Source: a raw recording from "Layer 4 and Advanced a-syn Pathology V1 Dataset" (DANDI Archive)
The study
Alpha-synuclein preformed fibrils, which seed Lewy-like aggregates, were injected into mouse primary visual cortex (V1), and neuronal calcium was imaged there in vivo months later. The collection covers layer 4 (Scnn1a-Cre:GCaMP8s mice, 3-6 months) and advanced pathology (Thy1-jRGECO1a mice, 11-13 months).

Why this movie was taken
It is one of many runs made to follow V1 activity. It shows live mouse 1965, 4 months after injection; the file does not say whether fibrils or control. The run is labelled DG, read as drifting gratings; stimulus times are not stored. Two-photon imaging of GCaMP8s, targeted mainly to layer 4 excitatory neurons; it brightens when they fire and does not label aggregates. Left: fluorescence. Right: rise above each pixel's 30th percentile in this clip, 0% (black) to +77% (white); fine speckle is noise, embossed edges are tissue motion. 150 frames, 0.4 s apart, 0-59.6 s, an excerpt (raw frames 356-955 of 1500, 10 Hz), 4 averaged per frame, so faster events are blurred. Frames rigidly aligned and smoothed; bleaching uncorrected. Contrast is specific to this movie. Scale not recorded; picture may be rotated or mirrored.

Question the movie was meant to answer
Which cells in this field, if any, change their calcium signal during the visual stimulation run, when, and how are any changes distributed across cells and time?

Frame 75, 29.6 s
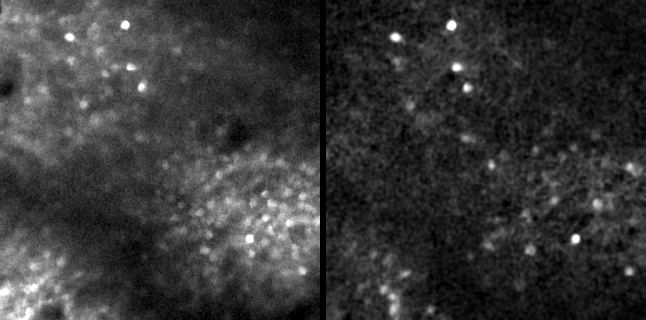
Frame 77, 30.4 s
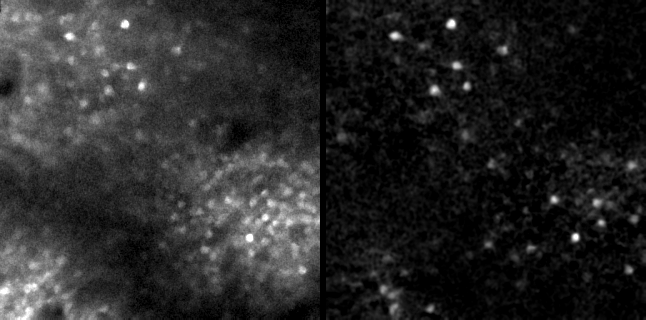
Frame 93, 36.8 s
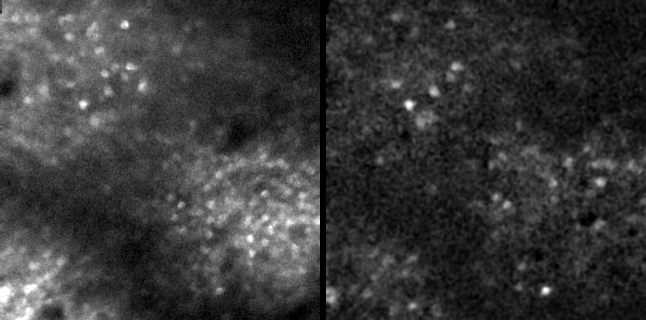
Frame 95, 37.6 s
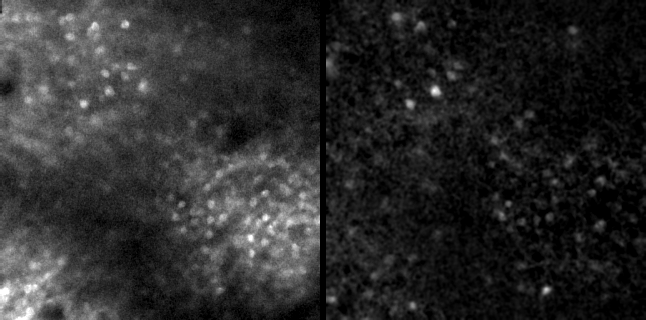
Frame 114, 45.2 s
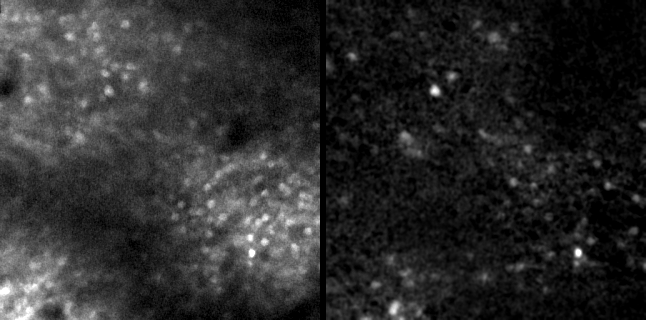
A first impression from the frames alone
Part of the 26-31 s ensemble comes back at 53-56 s, with three cells starting in the same order. The notes treat returning cells one by one. Comparing positions across the sheets, several neurons of the broad 26-31 s set appear at the same sites about 24-27 s later. The second upper-left cell builds at 26.4 s and jumps again at 53.2 s. The strong lower-right cell switches on at 28.0 s, is weakly up again by 52.4 s and strong by about 54 s. The lower upper-left cell is up from 30.4 s and again from 54.8 s. Their strong rises follow the same order in both epochs, compressed the second time. The topmost upper-left cell also returns by 56.0 s but breaks the order, since it led the first epoch, and the bright lower-right cell near the right edge does not return. Members lie in two separate patches, so local tissue movement alone is a poor explanation. A repeated stimulus would fit, as would spontaneous reactivation of an ensemble. With three ordered cells picked after the fact, chance is a serious alternative.

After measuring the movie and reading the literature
Few cells fire again; ensemble return unproven
In one minute of recording from mouse visual cortex, 3 of 4 named neurons clearly lit up again about 24-34 s later, but of 22 cells in the early group only 7 were active again when chance predicts about 5, and a hint that returning cells keep a shared delay near 24 s depends on the analysis settings.

Two needed tests cannot be run: aligning activity to the stimulus log, which is not stored, and looking for further returns in the 90 s of the run outside this clip. A third, whether the early group returns as a group, came out near chance.

The individual returns are real for 3 of 4 named cells. The second upper-left neuron rises at 24.8 and 53.2 s, the lower one at 30.4 and about 55 s, the topmost at 21.6 and, weakly, 56.0 s. Their centres match within about 0.3 px and residual tissue shift is at most 0.4 px. The lower-right neuron switches on at 28.0 s but has no detected second onset; it rises gradually while a neighbour 6 px away switches on at 52 s. The named order is thus scorable for 2 of 3 cells, and the topmost cell, first before, is last after.

Of 22 cells active at 26-31 s, 7 were active again, against 5.1 in shifted traces (p=0.22); only the lowest threshold reached p=0.049. Ten of 115 cells had onsets in both epochs, 11 expected, and population vectors show no 24-27 s recurrence. The same membership test finds 11 of 20 against 3.5 in the same mouse a month earlier, with a 24 s period.

Against my reading, the ten returning cells are not randomly timed. Seven have lags of 23.2-25.6 s (p=0.014), and their order is correlated (tau 0.71, p=0.011). A scan over windows picked the claimed epochs as best, unmatched in 300 permutations at one setting, but other settings gave p=0.05-0.91, and the excess of 24.4 s intervals fails correction (p=0.26-0.94). A shared delay alone would preserve order. Since other runs show activity clocked near 4 s, a repeated grating driving a few cells is the leading alternative; that the 4 s clock is the stimulus is inferred.

Processing cannot easily have made the three clear returns. Averaging four frames limits timing to 0.4 s, so small order differences are unreliable. The excerpt holds only two candidate epochs, so periodicity cannot be established. Display clipping and the right panel's baseline affect how cells were picked, not the left-panel traces. Global brightness steps could align some weak onsets.

Repeat firing in named cells is seen; group return is not shown; cause is untested. Recurring V1 ensembles are known in layer 2/3 (PMC8376248); what is left is an unproven shared delay in a layer 4 minority. Fibril status is unknown, so nothing follows about pathology.

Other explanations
1. A repeated grating driving a minority of cells at about 24 s: about 35%. For: 7 of 10 returning cells have lags of 23.2-25.6 s; the same mouse a month earlier recurs at 24.0 s; three other runs show clocking near 4 s and 24 s is six such cycles. A common delay would by itself preserve order. Against: interval excess here is family-wise p=0.26-0.94; no 24 s population recurrence; onsets here are weakly clocked at 4 s (R 1.63, best period 7.0 s). That 4 s is the stimulus is an inference. Stimulus alignment cannot be run.

2. Spontaneous ordered reactivation: about 7%. For: the order statistic. Against: membership near chance; no spontaneous run for comparison.

3. Artefact: about 3% for the three upper-left cells (same centroids, shift at most 0.4 px). Larger for the dim members of the shared ten, since global brightness steps up around 29.6, 53.6 and 56 s and could synchronise weak onsets; ring subtraction reduces but may not remove this. Neighbour contamination is real for the lower-right cell.

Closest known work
PMC8376248 (passages opened) is the nearest: recurring ensembles in mouse V1 layer 2/3, spontaneous and grating-evoked, tested with circular-shift surrogates. Same: V1, two-photon calcium imaging, recurring coactive cells. Differs: layer 2/3, 50 grating presentations, ensembles defined statistically, no onset-order claim in the passages read. Left as new here: at most a shared delay near 24 s in 7 of 10 returning layer 4 cells, unproven.

PMC8643497 (passages opened): fibril-seeded mice, somatosensory layer 2/3, raised activity and synchrony. Same: fibril seeding and calcium imaging. Differs: area; no ensemble replay in the passages read.

PMC6971207 (abstract opening only): layer 4 excitatory V1 neurons, repeated gratings, plasticity over days.

PMC8397766 (abstract opening only): V1 grating responses highly stable across sessions.

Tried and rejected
Motion as the cause: rejected. Wrong cell identity: rejected for 3 upper-left cells; neighbour contamination upheld for the lower-right cell. Late riser at (68,103): a separate cell, silent at 26-31 s. Population recurrence at 24-28 s: not found. 24.4 s interval excess as proof: fails correction for scanning lags. Four-second clock in this run: weak in onsets (R 1.63); in global brightness 2.75 but as strong in dim tissue and below its 3.05 s peak. Start-to-end similarity in window correlations (0.24 at the longest lag): not pursued, since clip edges and baseline choice can make it. Seven-second onset peak here: uncorrected, left alone. My first draft dismissed the order correlation on the basis of overlapping windows (18% reach tau 0.70); permutation tests show that dismissal was too strong. Not runnable: stimulus alignment, the other 900 raw frames, cross-run cell matching.

